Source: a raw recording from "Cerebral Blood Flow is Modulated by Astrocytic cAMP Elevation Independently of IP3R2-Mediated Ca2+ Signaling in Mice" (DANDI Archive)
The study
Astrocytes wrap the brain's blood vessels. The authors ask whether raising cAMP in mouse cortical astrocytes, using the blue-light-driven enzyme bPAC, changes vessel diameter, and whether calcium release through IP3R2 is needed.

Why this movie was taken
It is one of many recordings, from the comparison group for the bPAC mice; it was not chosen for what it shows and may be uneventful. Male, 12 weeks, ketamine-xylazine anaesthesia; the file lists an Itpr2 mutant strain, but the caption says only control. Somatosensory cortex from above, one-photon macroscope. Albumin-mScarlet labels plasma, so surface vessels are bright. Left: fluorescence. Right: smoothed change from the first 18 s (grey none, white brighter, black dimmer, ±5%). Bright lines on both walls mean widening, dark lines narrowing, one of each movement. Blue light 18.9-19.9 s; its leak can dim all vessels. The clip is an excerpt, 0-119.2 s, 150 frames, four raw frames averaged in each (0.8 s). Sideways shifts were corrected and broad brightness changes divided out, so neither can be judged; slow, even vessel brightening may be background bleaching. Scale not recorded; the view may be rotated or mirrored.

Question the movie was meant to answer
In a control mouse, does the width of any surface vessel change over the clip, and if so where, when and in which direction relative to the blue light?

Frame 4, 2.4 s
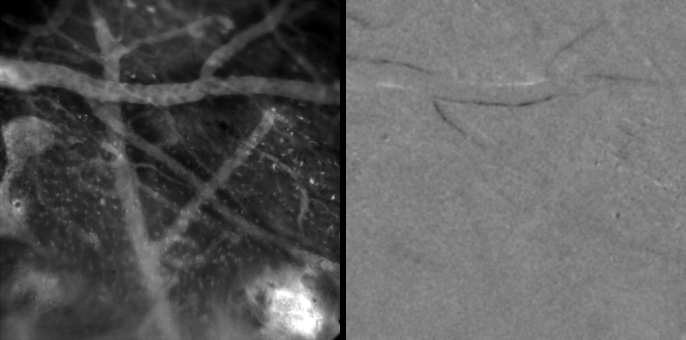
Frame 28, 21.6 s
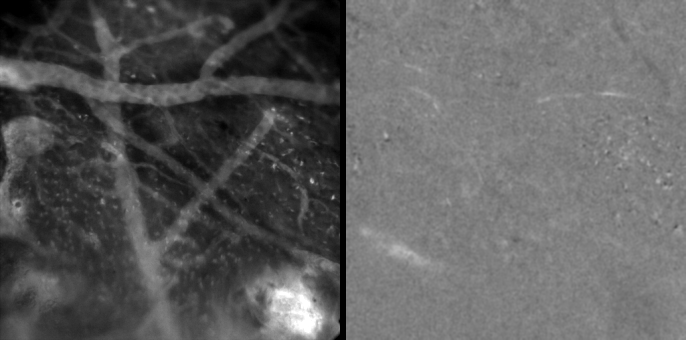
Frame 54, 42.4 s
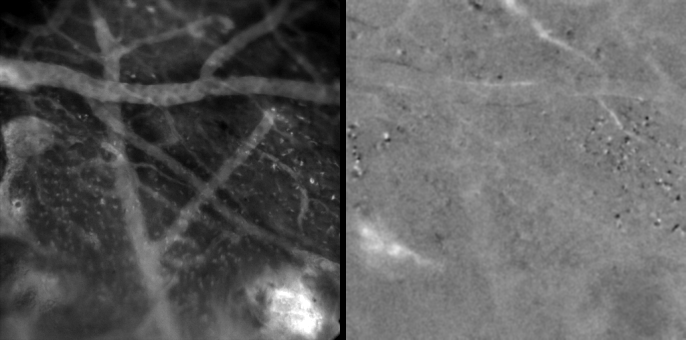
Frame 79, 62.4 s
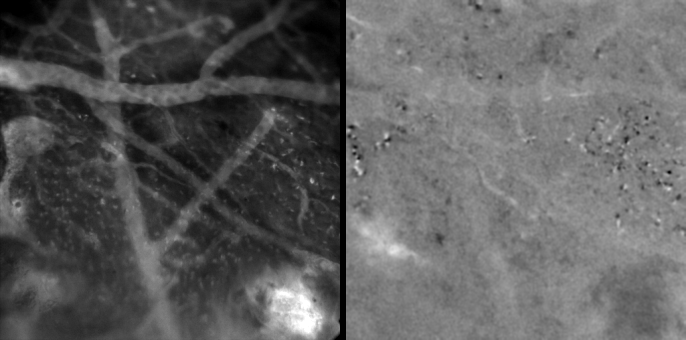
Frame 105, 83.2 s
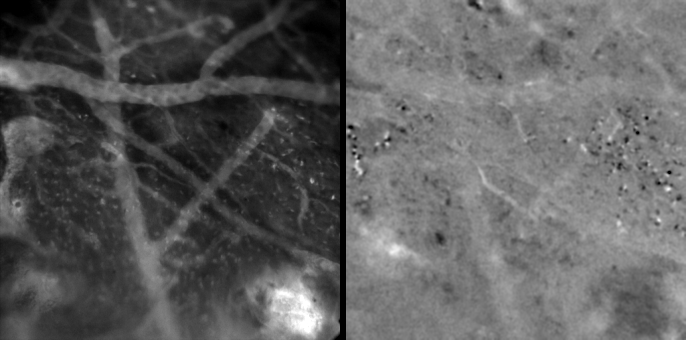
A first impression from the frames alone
A fixed point in one fine vessel separates plasma-poor from plasma-rich blood, repeatedly and from before the light. Seen: at 6.4 s (before the light), weakly at 27-50 s, and strongly at 60.8, 64 and 88 s, the bent stretch darkens while the adjoining continuation brightens; at 54.4 s the darkening is strong but the continuation brightens only weakly. The sign flips at nearly the same point each time. The dark stretch extends past the long vessel, so a shadow on that vessel alone does not explain it. Known: red cells displace labelled plasma, so packed cells look dark and cell-poor plasma looks bright. Inference: the bend may be a junction or narrow point where red cells pile up on one side while plasma passes, a brief reversible jam or skimming site. The notes proposed uneven red-cell distribution; the stationary boundary is the extra clue. The 6.4 s event shows that light is not required.

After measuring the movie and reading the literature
Cell-rich and cell-poor blood meet at a junction
In one control mouse, a small brain-surface vessel turned dark in seven frames while its neighbour stayed brighter than at the start, most likely because two streams with different amounts of red cells meet at an ordinary vein junction; no fixed barrier was found, but flow was not imaged directly.

What cannot be tested comes first. Flow direction, speed and depth were not recorded, and the unaveraged frames are not available. The cause of the events is therefore untested, and everything below concerns one vessel in one control mouse.

Red cells exclude labelled plasma, so a vessel with many cells looks dimmer (established knowledge; shown in capillaries with this label family). The first reader saw a fine vessel dark on one side of a bend and bright on the other, and proposed a fixed jam or skimming site.

The dark events are real: 7 of 150 frames, six episodes at 54-88 s, each 2.0-3.7% against a spread of 0.34%. The other limb is above 2 SD in 6 of 7. However, it is also above 3 SD in 23 of 41 nearby non-event frames, so its brightness is largely a separate, longer state. The 6.4 s event is only 1.4 SD, and no strong event precedes the light.

A fixed barrier is not supported. In 26 of 31 bright non-event frames a brighter lane continues along the outer wall of the 'dark' limb, against 11 of 108 other frames. The outer lane follows the bright limb in the raw panel too (r 0.57; null -0.17 to 0.15), and flank checks exclude a processing halo. The inner lane's opposite sign barely exceeds chance. The sign boundary ranges from -14 to +7 px.

A third faint vessel meets the same point, and brightness changes travel from the bright limb to the junction and then west, also with event frames left out. A small venous confluence fits best, about 65%. Its weak point is that the presumed cell-rich tributary dips only 0.1-0.4%. A jam or a brief narrowing remains possible.

All 7 events coincide with brightening of a separate tree (r -0.77; most extreme shifted value -0.26). This argues against a purely local cause; a shared pressure or flow change is inferred.

Repetition is limited. Control 164 has opposite lanes at one junction (12 frames against 8, two before the light), but not at a second (4 against 87), and overlapping vessels are not excluded. Recording 160 showed none; three movies fluctuate too little to test.

Four-frame averaging blurs fronts, and averaging could mix a dark and a bright moment into apparent lanes, though not sort them to matching walls. The 2-minute excerpt cannot show how common the events are. The projection hides depth.

The nearest paper opened, PMC6750893, covers uneven red-cell partitioning in cortical capillaries. What is new is only this wide-field example and its synchrony. The source paper could not be opened.

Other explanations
1. Local reversible jam or narrow point (about 10%). For: darkening is strongest beside the bend (-2.2 to -3.1% against -0.7 to -1.5% further west). Against: the bright lane passes the bend in 26 of 31 bright non-event frames; 7 of 7 events coincide with a remote tree. That argues against a purely local cause, but a jam set off by a shared pressure change is not excluded.

2. Brief narrowing of the bent limb (about 10%). For: width and brightness cannot be separated in so thin a vessel. Against: lanes within it outside events; no paired wall lines.

3. Skimming at a diverging branch, W feeding SE and SW (about 6%). Against: opposite lag order. Stalled or reversed flow during events could rescue it.

4. Two unconnected vessels at different depths (about 6%). Against: continuous stripe through the bend. No z-stack.

5. Motion, focus, light leak or processing (about 3%). Against: no relation to vein movement or shift; lanes in the raw panel and no halo; events 34-69 s after the pulse ends.

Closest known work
Nearest opened: PMC6750893 (passages read), in vivo velocities and simulation at mouse cortical bifurcations. Same: red-cell partitioning makes hematocrit uneven, and flow fluctuates. Differs: capillaries, time-averaged, no layered streams at a confluence. Left as new: the example itself, seen by wide field, with its synchrony with another tree.

PMC9606131 (passages read): Alb-mScarlet label; red cells are dark gaps in capillary scans; wide-field imaging of surface vessels. The passages read show no junction streams.

PMC13351919 (passages read): red cells linger at bifurcations, hamster skinfold, labelled plasma. Same: transient residence at a junction. Differs: single cells, muscle, arteriole and capillary splits.

PMC10487464 (passages read): similar preparation and label, awake; arteriole diameter in the passages read.

PMC4605724 (passages read): venular network flow by laser speckle; no side-by-side streams in the passages read.

PMC4552763 (abstract only): simulated complete separation of plasma and cells.

Side-by-side streams below a venous confluence are established knowledge; checks found no open paper showing them here.

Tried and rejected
Antiphase-pair scan over all six movies: 0 of 1,132 pairs in this movie, 28 of 1,120 in 160, 95 of 15,018 in 164. It missed the visible case here, because the two limbs are not antiphase overall, so its blanks are not evidence; 176, 177 and 188 gave no pairs at all.

164 lanes: at (244-262,175) left vs right lane r -0.21 (high-pass -0.15), a single-peaked mean profile, but two overlapping vessels are not excluded. Second stem (265-295): lanes r 0.86, opposed 4, same 87; tributaries did not predict the lane difference (r 0.18, 0.19, -0.05; all inside null). My earlier wording of 'several junctions' with 'paired lanes in one vessel' is withdrawn. Fixed boxes there depend on slow offsets.

Motion as cause: no. Strictly fixed boundary: no. Simple opposition of limbs: weak. Late frames 137-150 flagged by fixed boxes are not dark events on the background-subtracted trace.

